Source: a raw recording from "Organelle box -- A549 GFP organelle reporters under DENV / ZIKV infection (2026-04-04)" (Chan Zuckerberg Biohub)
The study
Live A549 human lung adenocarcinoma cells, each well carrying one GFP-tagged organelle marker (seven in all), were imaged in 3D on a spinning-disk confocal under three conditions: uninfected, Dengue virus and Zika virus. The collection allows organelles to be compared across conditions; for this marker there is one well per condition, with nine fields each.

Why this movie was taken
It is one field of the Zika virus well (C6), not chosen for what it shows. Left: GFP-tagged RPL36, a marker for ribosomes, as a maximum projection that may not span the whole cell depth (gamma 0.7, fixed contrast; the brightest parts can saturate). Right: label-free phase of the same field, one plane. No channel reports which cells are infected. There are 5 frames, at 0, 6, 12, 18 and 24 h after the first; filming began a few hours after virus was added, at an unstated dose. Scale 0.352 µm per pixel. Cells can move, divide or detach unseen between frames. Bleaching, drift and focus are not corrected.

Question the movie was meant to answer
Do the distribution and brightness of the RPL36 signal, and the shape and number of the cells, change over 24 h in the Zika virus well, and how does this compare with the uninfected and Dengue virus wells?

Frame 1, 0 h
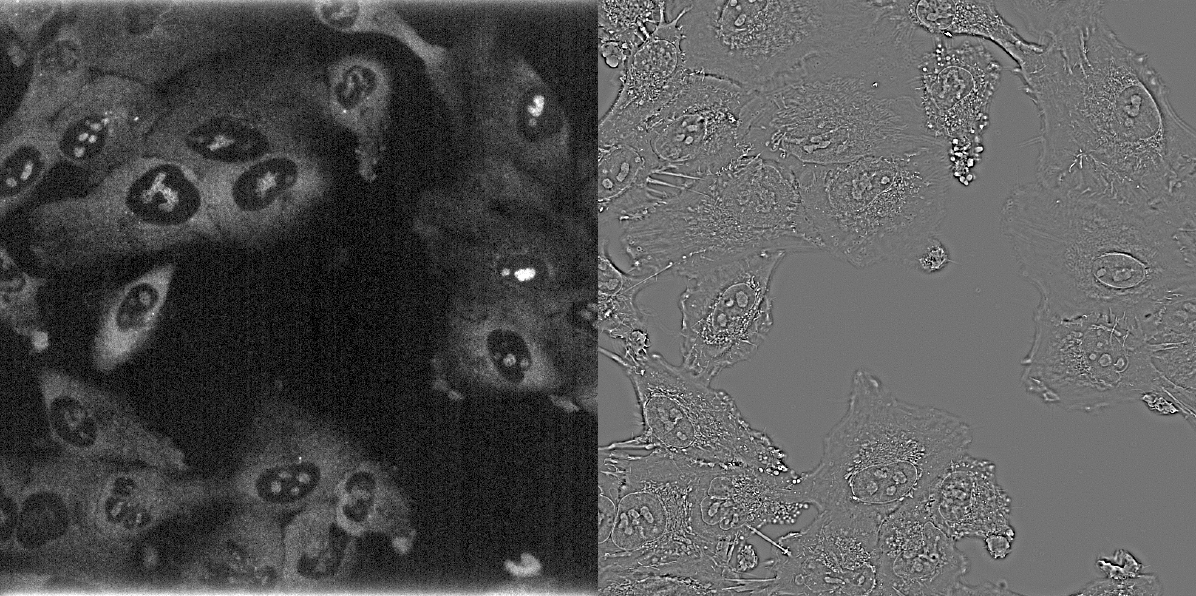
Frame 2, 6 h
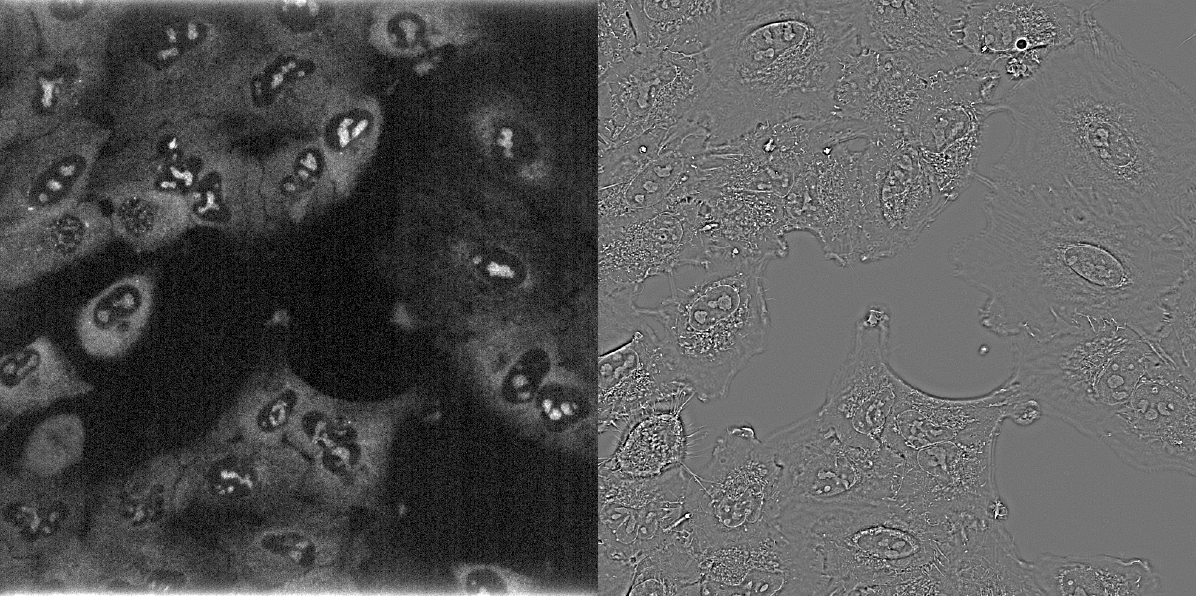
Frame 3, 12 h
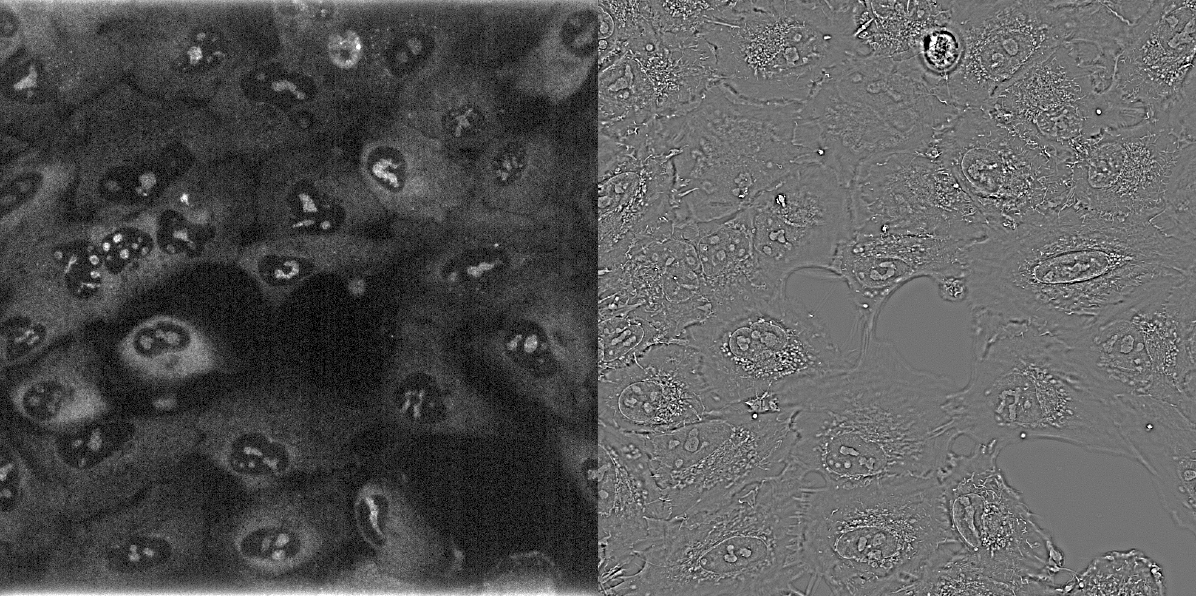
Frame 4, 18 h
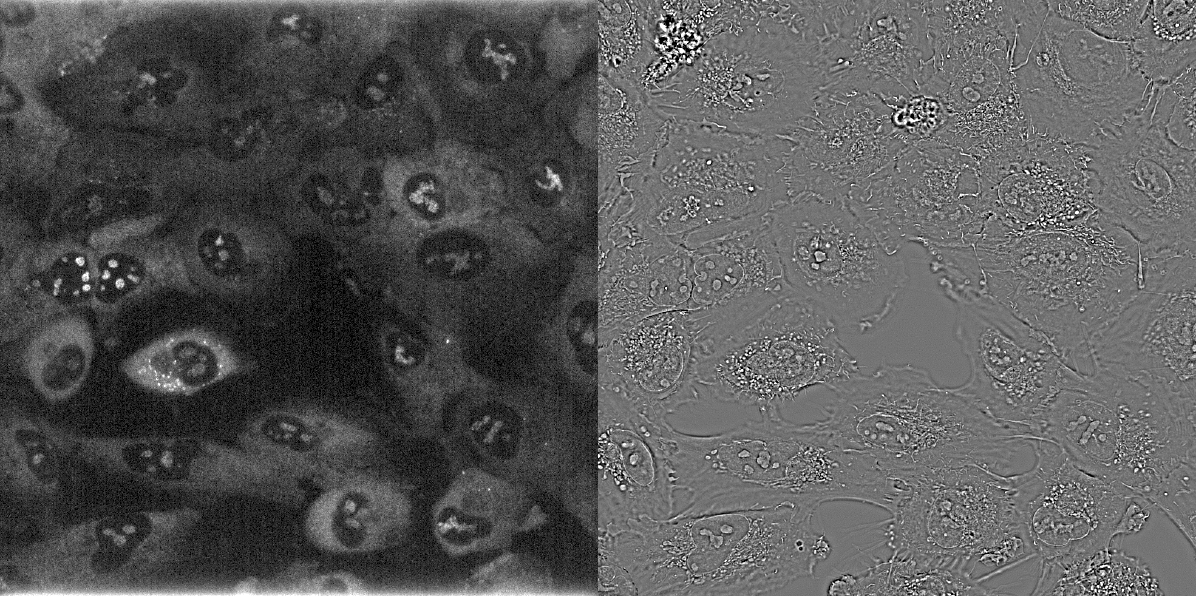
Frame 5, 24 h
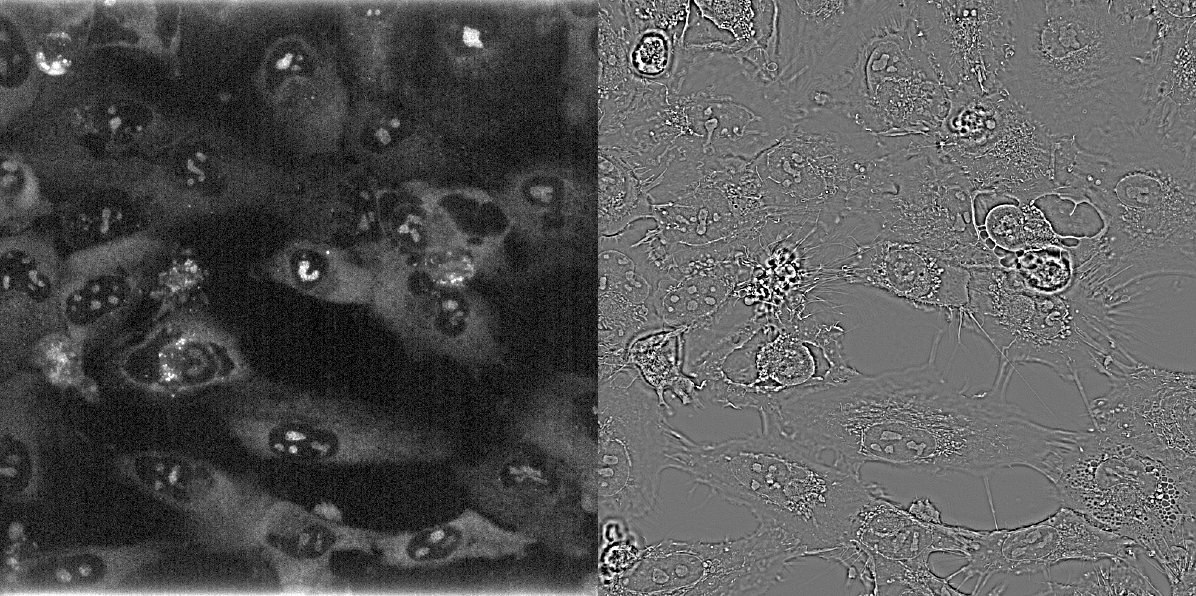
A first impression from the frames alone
Ribosome-poor zone beside the nucleus, then RPL36 specks, then large vacuoles in one cell. In the frames, this cell has a small RPL36-poor spot beside its nucleus, arguably at 6 h and clearly at 12 h. Many specks surround a larger zone at 18 h, and large RPL36-free crescents flank the nucleus at 24 h, with the specks still packed on one side. A few isolated specks near the nucleus are already visible at 0 h, so only the gathering of many specks is new. Gathering on one side of the nucleus fits transport to the microtubule-organizing centre (aggresome, lysosomes or Zika replication membrane), and the order suggests that a sorting or proteostasis failure precedes swelling. This is one cell, identified by position and brightness, and its infection is unknown.

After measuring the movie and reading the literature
Ribosome-poor pocket, specks, then vacuoles: one cell
One cell in a Zika-exposed well showed a small ribosome-poor pocket beside its nucleus, then bright specks, then large empty vacuoles, but only 1 of 6 vacuolated cells seen showed all three steps, and similar pockets occur in uninfected cells.

The tests that would decide this cannot be run: no label shows infection, ER, Golgi or lysosomes, and frames are 6 h apart. The one control I could run for the pocket came out against a virus-specific reading: in condition-hidden crops, grey juxtanuclear spots were scored in 5 of 29 Zika and 3 of 35 uninfected crops (p=0.45), with low power and possible repeats of the same cell.

What is seen is one cell. At 6, 12 and 18 h a spot beside the nucleus has 0.38, 0.57 and 0.47 of nearby RPL36 signal. It is darker than all other tested cytoplasm at 6 and 12 h, but only equals the minimum at 18 h. Contrast is strongest at 6 h, so a steady build-up is not shown. At 18 h, 19 bright specks stand where there had been 0 or 1, moderately biased to one side; with a lower threshold the rise is smaller. At 24 h two RPL36-free vacuoles with sharp phase borders flank the nucleus. The grey area beside it is brighter than the vacuoles but no longer poorer than the remaining cytoplasm.

The full order occurs in 1 of 6 vacuolated cells. A pocket preceded vacuoles in 2 of 6, one faint (0.87). One Dengue cell lacked a clear pocket and three could not be judged. A speckled ZIKV_5 cell did not vacuolate. Hence nothing general follows about specks or sorting failure preceding swelling. Vacuolated cells were found in 3 of 3 Zika fields, 1 of 1 Dengue and 0 of 2 uninfected, from one well each and counted by eye.

Could the image processing produce it? A maximum projection hides dark pockets rather than making them, so a dark spot means low signal through the projected depth; but the projection may miss part of the cell, and it can lay specks at other depths over the pocket's rim, so "around" is two-dimensional. The vacuoles also appear in single-plane phase. Resizing and gamma do not move structures; clipping affects a few speck pixels.

The nearest opened paper, EM of Zika factories with ribosomes generally missing and a presumed later vacuolar stage, and live ER imaging of perinuclear Zika compartments, make pocket and vacuoles expected in infected cells. A Golgi/centrosome area explains the pocket almost as well. What is left as new is the speck stage in one cell, cause unknown. NS3 or dsRNA, Golgi and lysosome labels with dense imaging would decide.

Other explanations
1. Ordinary Golgi/centrosome area, ribosome-poor in any cell (established knowledge). For: pocket already clear at 6 h and the null condition-hidden comparison. Against: no direct evidence; some uninfected hits may be micronuclei. About 0.4.
2. Aggresome. Against: the pocket is dim at 6-18 h, where accumulated RPL36-GFP would be bright; an aggresome of other proteins is not excluded. About 0.05.
3. Sorting or proteostasis failure, marked by specks, causing the vacuoles (first reader). For: order in 1 cell. Against: 5 of 6 vacuolated cells showed no comparable speck stage in the frames seen, though with 6 h gaps a brief one could be missed; a speckled ZIKV_5 edge cell stayed unvacuolated through 24 h. Untested as a mechanism; about 0.1.
4. Microtubule transport to the organizing centre (first reader). Untested here; published Zika compartments converge independently of microtubules, though that says nothing about the specks.
5. Micronucleus or nuclear lobe. Intermediate grey, without nucleolus or clear phase border. About 0.05-0.1.
6. Different cells at 18 and 24 h. About 0.05-0.1.
7. Death unrelated to virus (well density, light). Only one well per condition. About 0.2.

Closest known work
Nearest opened: PMC8435300 (passages), EM of Zika-infected glioblastoma cells: packed factories, then (order assumed) bloated-ER factories with ribosomes generally missing. Same: ribosome-poor factory and vacuoles. Differs: fixed cells, no RPL36 specks. Left as new: only the specks at the pocket's side, in 1 cell.
PMC10754076 (opened, passages): live ER compartments in Zika infection converge beside the nucleus, 50-300 µm², independent of microtubules. Differs: ER marker, not ribosomes.
PMC5915449 (opened, passages): perinuclear Zika factories from 12 h in Vero; dengue antigen even in the cytoplasm. Fixed cells.
PMC11496782 (opened, passages): live label-free dark perinuclear ovals in JEV-infected Vero cells, bordered by NS3. Other virus.
PMC6971992 (opened, passages): review; ER-derived vacuoles and paraptosis-like death in Zika, citing Monel 2017 (EMBO J). I tried ids for Monel 2017 and Cortese 2017 from memory; neither opened.
PMC10766649 (opened, passages): Zika relocates actin, tubulin, vimentin and E protein near the nucleus.
Listed by search, not opened: PMC9640912 (live ER reporter, dengue); PMC6952998 (autophagic ribosome turnover).

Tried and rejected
Came out against the reading: condition-hidden pocket scoring did not separate Zika from uninfected. It is weak both ways: I had already seen the fields and some cells, crops of the same cell may recur across frames, 27 non-cell crops were dropped, and power is low. It did recover one pocket judged real by eye (the ZIKV_5 cell, crop 92); none of the 6 usable main-movie crops was scored positive, and I did not check whether the focal cell was among them.
Failed: automatic cell mask at 18-24 h, replaced by hand-drawn ellipses. First montage too small (revealed in a check, unused). Whole-field speck counts mix nucleoli with specks, so they cannot compare conditions.
Cannot be run: infection, ER, Golgi or lysosome labels; dense imaging; all nine fields per condition. The limits on movies (5) and calls (40) are used up. ZIKV_6, DENV_3, DENV_6 and uninfected_0 were not opened.

